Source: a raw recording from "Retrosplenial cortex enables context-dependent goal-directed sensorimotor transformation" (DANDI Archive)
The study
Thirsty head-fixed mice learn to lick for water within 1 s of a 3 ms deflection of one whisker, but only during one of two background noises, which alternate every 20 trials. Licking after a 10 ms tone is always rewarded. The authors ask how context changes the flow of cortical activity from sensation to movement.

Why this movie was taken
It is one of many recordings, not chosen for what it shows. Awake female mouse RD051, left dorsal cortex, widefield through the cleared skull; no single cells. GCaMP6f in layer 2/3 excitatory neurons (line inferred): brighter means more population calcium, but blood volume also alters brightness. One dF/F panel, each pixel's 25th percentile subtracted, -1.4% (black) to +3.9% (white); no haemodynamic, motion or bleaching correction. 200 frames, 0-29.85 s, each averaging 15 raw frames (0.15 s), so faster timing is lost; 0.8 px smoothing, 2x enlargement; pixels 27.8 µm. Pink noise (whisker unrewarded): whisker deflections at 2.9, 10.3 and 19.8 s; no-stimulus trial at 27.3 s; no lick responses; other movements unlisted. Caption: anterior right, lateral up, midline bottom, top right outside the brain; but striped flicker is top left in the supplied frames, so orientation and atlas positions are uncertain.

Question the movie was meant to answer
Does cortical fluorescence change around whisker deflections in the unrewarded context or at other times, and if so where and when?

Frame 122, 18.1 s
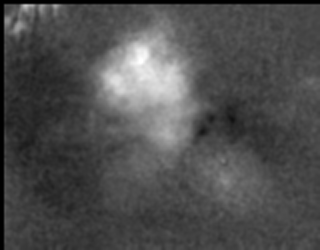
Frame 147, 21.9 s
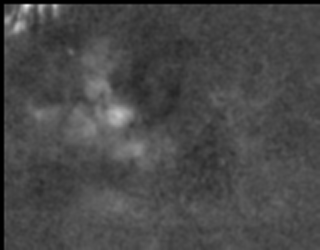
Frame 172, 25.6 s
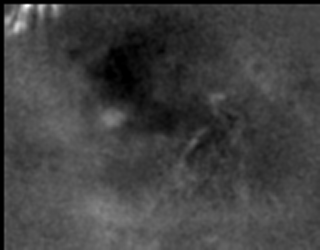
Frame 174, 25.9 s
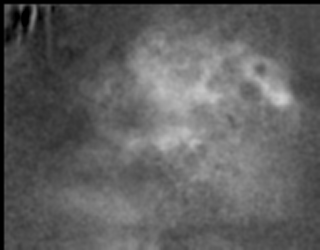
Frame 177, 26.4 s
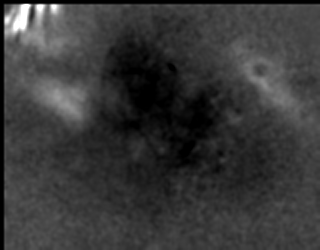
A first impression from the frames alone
One whisker-cortex focus stays active for about 6 s while the rest of cortex cycles around it. Seen: the focus is present at 20.4, 21.3, 21.9, 22.1, 22.9, 23.9, 24.6 and faintly at 25.5 s, while partners appear and vanish (midline-side focus at 21.3 s, lateral limb at 22.9 s). Earlier bursts faded within about 0.3 s. The notes place its start at 19.2 s, before the 19.8 s touch. Known: GCaMP6f decay is far shorter than 6 s. Inference: neurons fire repeatedly at one site. Self-sustaining recurrent firing, sustained whisking or object contact, or an attention-like gain state during the unrewarded noise are all possible.

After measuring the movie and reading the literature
One whisker-area spot stays bright six seconds
In one awake mouse, on one occasion, a small patch near the brain's whisker-touch area stayed bright for about six seconds around an unrewarded whisker tap while distant cortex became unusually still; continued touch is a likely but untested cause, because no whisker video was available.

First, what could not be tested: the cause. Whisker behaviour and a calcium-independent channel are absent from these files, and this is one event in one of six movies.

What is seen is robust as an event. A spot beside the mapped whisker sensory area stayed bright from about 19.3 to 25.3 s, at or above 2.4% in 34 of 40 frames. The regional peak was within 9 pixels of one point in 37 of 39 frames. Isolated bursts at the same spot fade in about half a second, so sensor decay alone does not explain it. Percentile subtraction and 0.15 s averaging cannot manufacture a 6 s rise, though averaging could hide gaps between repeated touches.

Two details of the first description change. Distant cortex did not keep cycling: its frame-to-frame change was 0.45 just before, 0.25 during, and 0.47 after. And the rise before the 19.8 s tap was a broad wave; the compact spot settled at 19.8-20.1 s, without a clear immediate step at the tap. Partners were brief, medial at 21 s and lateral near 23 s.

The event's rarity is less secure. With an absolute threshold no other movie comes near it, and at two standard deviations it lasts 6.45 s against 2.55-3.75 s elsewhere in the S1 window. But at one standard deviation the GFP control gives 8.25 s, from much smaller signals. Surrogates built from the preceding frames never reproduce the run, while those including the plateau gave P=0.004 to 0.21 and another test P=0.34. The spot was also chosen after seeing it.

Continued touch is the likeliest cause (about 45%). C2 was the only untrimmed whisker, and layer 2/3 barrel neurons sustain activity during continuous touch (PMC6565743), the nearest known result. But the spot is not shown to be the C2 column: none of the three deflections evoked an immediate compact response there. Mapped whisker motor cortex was flat although it could respond at other times, against vigorous whisking. Local reverberation, a state change and blood-volume contributions remain open; a vessel darkened during the plateau. Attention is a weak fit (PMC12219055).

The source passages read do not report it. No claim about context, the tap or other mice is justified. The authors' tracked whisker video could decide.

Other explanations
1. Self-sustained local activity without continuing touch: about 20%. For: compact lock-in at 19.8-20.1 s, flat mapped wM1, distant cortex quiet over the same interval. Against: rise starts before the deflection; other deflections gave short responses; touch not excluded.
2. Free whisking or a general state change without contact: about 15%. For: far-cortex change halves abruptly with the plateau and recovers with its end; slow fluctuations fall in whisking. Against: does not explain one spot; wM1 flat.
3. Blood volume, motion, display: about 10%. For: no 405 nm channel; GFP gives 6-8 s compact patches at thresholds of 1-1.5 of its own small sd; a line-like vessel darkened from 19.8 to 24 s, and the focus reached the display floor at 26.55-27.6 s. Against: GFP compact maximum is 0.41, plateau mean is 1.12; rapid offset; low corner flicker. GFP is another mouse and line.
4. Attention-like gain: about 5%. PMC12219055 finds whisker-specific boosting of evoked responses after reward, with largely flat pre-stimulus traces; not a plateau.
5. Abnormal focal event of a GCaMP line: about 5%. PMC5604087 describes large brief flashes; this is long and no taller than ordinary bursts.

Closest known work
NEAREST, PMC6565743 (opened): L2/3 barrel-cortex neurons sustain calcium responses through continuous wall touch, running or resting. Same: area, layer, seconds-long activity. Differs: imposed touch, cellular imaging. Left as new: only a single widefield example of a strong 6 s spot with distant cortex quiet, around a brief tap.
PMC7142160 (opened): widefield L2/3 GCaMP6f; barrel cortex most active during imposed texture touch; averages.
PMC10263341 (opened): barrel-cortex membrane potentials; slow fluctuations fall in long whisking; no maps.
PMC12219055 (opened): whisker-specific attention boosts evoked responses.
PMC10731520 (opened): widefield signal grows with duration of whisking or forelimb behaviour.
PMC5604087 (opened): brief aberrant GCaMP events. PMC12119086 (opened): haemodynamic signals in GFP.
PMC11405846 (not opened; abstract): responses decrease in touch sequences.

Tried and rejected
Repeated frames: none; corner flicker low. Sensor decay rejected. Display and processing: the 25th-percentile subtraction is constant in time per pixel and the 15-frame mean spans 0.15 s, so neither can create a 6 s rise; averaging can hide gaps between touches, clipping hid the peak in 4 plateau frames, and a 30 s excerpt was searched for its most unusual stretch. Removing each pixel's median left the main run at 6.45 s at 2 sd.
My earlier reading that the quietening began at 13-14 s was a windowing effect: 6 s windows overlapped the plateau; direct comparison shows 0.45 before, 0.25 during. My use of the 10.3 s response as a C2 locator is withdrawn as weak: late.
Against the reading: P=0.34, P=0.18-0.21; scaled-threshold runs elsewhere, GFP included. Size left open: width about 0.8 or 0.4 mm, as 27.8 um may mean displayed or original pixels.

